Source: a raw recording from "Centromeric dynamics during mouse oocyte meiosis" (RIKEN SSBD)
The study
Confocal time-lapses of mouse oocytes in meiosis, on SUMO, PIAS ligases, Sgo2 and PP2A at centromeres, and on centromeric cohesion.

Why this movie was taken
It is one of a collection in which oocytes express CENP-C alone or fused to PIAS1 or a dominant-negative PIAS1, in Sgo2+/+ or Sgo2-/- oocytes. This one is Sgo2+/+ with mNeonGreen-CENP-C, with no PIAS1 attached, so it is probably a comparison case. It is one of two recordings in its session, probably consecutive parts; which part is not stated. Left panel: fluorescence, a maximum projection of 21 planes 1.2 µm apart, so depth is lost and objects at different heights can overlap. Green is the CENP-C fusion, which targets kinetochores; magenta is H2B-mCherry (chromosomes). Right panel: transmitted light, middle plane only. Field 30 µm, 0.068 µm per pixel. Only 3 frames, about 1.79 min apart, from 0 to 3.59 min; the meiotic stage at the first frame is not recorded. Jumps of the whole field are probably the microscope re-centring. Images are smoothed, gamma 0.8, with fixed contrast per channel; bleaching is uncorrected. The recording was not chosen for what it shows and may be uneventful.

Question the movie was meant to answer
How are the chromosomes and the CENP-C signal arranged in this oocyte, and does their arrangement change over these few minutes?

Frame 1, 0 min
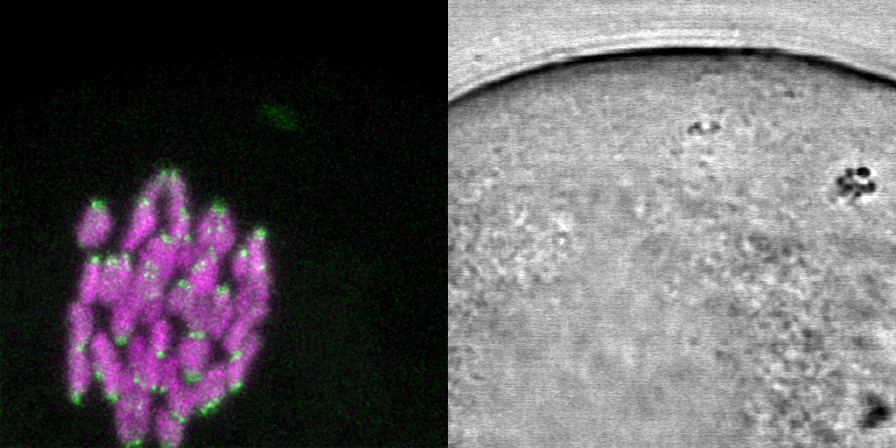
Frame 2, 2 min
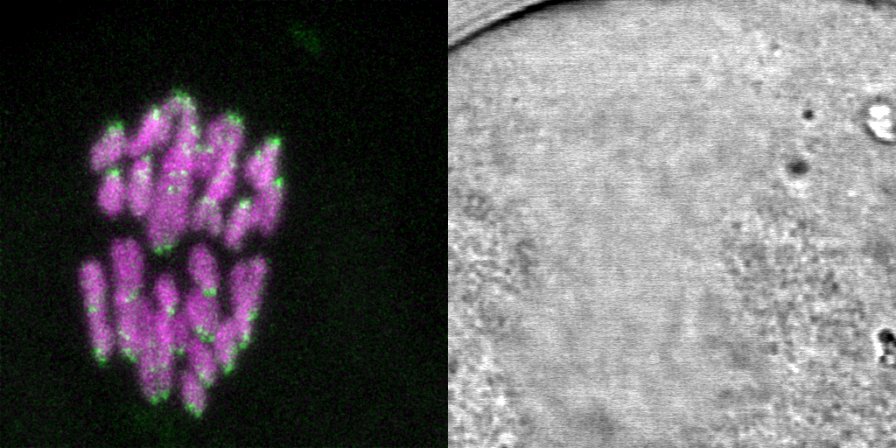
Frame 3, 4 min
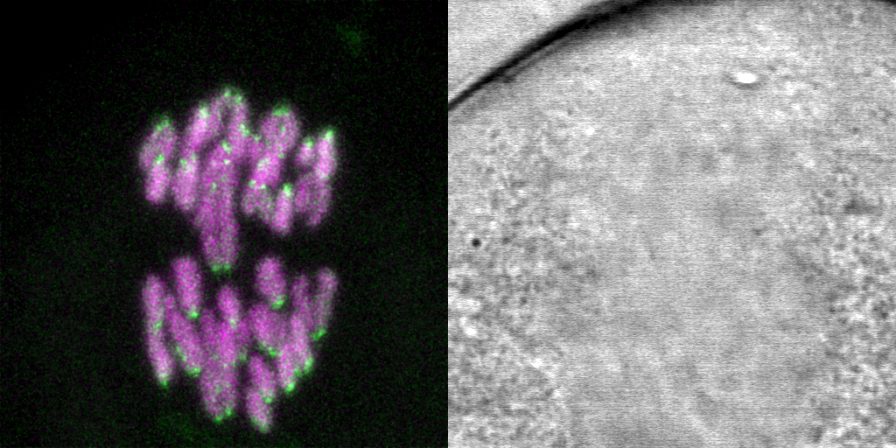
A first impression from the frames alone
One probable bivalent is left behind and lengthens across the gap after the other homologs have parted. Seen: at 2 min a broad chromatin body belongs to the cortical set but carries CENP-C on its inward end, the opposite polarity to its neighbours. By 4 min that end lies farther from the cortical neighbours and keeps pace with the deep set. CENP-C spots remain near the body's cortical end. By eye, the span from these upper spots to the inward pair grows from about 5 to about 8 µm, but which upper spots belong to the body is uncertain; one spot partway along it may be the same as one seen at 2 min, giving a much smaller change. Known: homologs part once the arm cohesin distal to chiasmata is cleaved. Inference: this bivalent keeps a link (residual cohesin, catenation or a very distal chiasma) for minutes longer than the rest, in a Sgo2+/+ cell without a PIAS1 fusion. If comparison cells do this often, it sets a baseline for judging PIAS1 or Sgo2 effects. Two already parted homologs sliding past each other in projection is the main alternative.

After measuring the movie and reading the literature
Trailing chromosome between separating sets; link not shown
In one mouse egg, as paired chromosomes part, one chromosome of the inner set trails the rest and overlaps the outer set while moving at its own set's speed; whether it is still joined to its partner cannot be told from a flattened image.

The tests that would decide this, single z planes and later frames, cannot be run here. Everything below is one body in one oocyte, clear in two of three frames, seen only in maximum projection.

The oocyte is in anaphase I: CENP-C leads at poleward tips and two sets part. One midline body, continuous with the cortical set, carries a CENP-C pair on its inward end. That part of the observation holds. The pair is also a true outlier of its set in the projection: 2.0-2.8 SD inward of the deep-set mean. This counts against a purely ordinary overlap.

Is it a bivalent still joined? Registering each set apart from the body, and tracking single deep spots, shows the pair moving 19 px deepward against a deep-set median of 17.5 px (SD 4.5). It does not slow. Sideways it moves slightly less than its set. The span to any consistent upper pair grows by 1.4-2.1 µm, about what the separating sets provide, so the reported 5 to 8 µm overstates the change and growth alone is no evidence of a link. The upper spots track poorly, so the partner is unknown. Whether the offset existed at 0 min rests on one weak spot with about a 10% chance match.

The chromatin evidence is split. In frame 3 two ridges run without a gap, and the stretch from upper ridge end to inward pair is 84 px, longer than four cleanly measured dyads of 46-66 px. This favours two homologs, joined or overlapping. There is no neck or thread, and a shoulder suggests a second chromosome's end. But no movie gave a clean example of a stretched link for comparison, so lack of thinning is weak. The broad kinetochore spread of each set is consistent with a tilted spindle, but pattern matching meant to support this failed its rotated control.

Could the projection have produced it? Yes: overlap at different depths gives the same continuity and, with tilt, the same trailing position.

Homolog separation was found in two of five other movies. One, PIAS1(dn), shows a similar body in a single frame; the CENP-C-alone one does not clearly. No baseline can be stated.

I place overlap of parted or normally parting homologs at about 55%, a persisting link at 25%, a trailing homolog without a link at 18%. Lagging in anaphase I is already reported in 15.1% of young-adult mouse oocytes and tied to cohesion strength (PMC13192740). The source paper was not found.

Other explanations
1. A late bivalent still joined, about 25%. For: continuous two-ridged chromatin over 84 px, CENP-C at both ends, dx slightly towards the cortical set. Against: no slowing, no thinning; continuity in projection does not show connection. Cohesin, catenation and distal chiasma are all untested.
2. A trailing deep-set homolog with no remaining link, about 18%. For: outlier position with full speed. Against: position along the view is unknown, so tilt could give the same.
3. Display or detection artefact, about 2%: both channels agree in two frames.

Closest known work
PMC13192740 (opened), nearest: live mouse oocytes; anaphase I lagging in 92.2% of juvenile and 15.1% of young-adult oocytes, reduced by weakening REC8 cohesion or raising separase activity. Same: trailing homologs in anaphase I in unperturbed oocytes, and excess cohesion as cause. Differs: population scoring and perturbation; no CENP-C polarity of a single body in the passages read. Left as new: nothing beyond one example with kinetochores marked.
PMC6680117 (opened): H2B-mCherry and CENP-C-EGFP; laggards in 15% of 71 oocytes, but in meiosis II.
PMC3816256 (opened): Sgol2 limits bivalent stretching, at metaphase I.
PMC4207608 (abstract only): topoisomerase II separates heterochromatin in fly oocytes.
PMC12871464 (abstract only): homologs fail to separate when SGO2 is mislocalised along arms.

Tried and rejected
Matching the two sets' kinetochore patterns by one shift: with strict spots it was barely better or no better than rotated controls, so it is not used; it had been expected to support tilt.
The inward-pair z of a check was computed on another spot and is withdrawn; corrected in a check.
A PIASdn L1 frame 40 strand as a stretched-link control: width 18-35 px, but dim out-of-focus material makes its identity unclear. There is therefore no positive control for a link in these movies, so the lack of thinning is weak evidence.
Frame 1 (121,340) as the body's inward end: with deep-set motion it maps to the rod ending near (137,298) in frame 2.
Body length by automatic half-maximum ran off its window, as did 3 of 7 reference dyads; those values are not used.

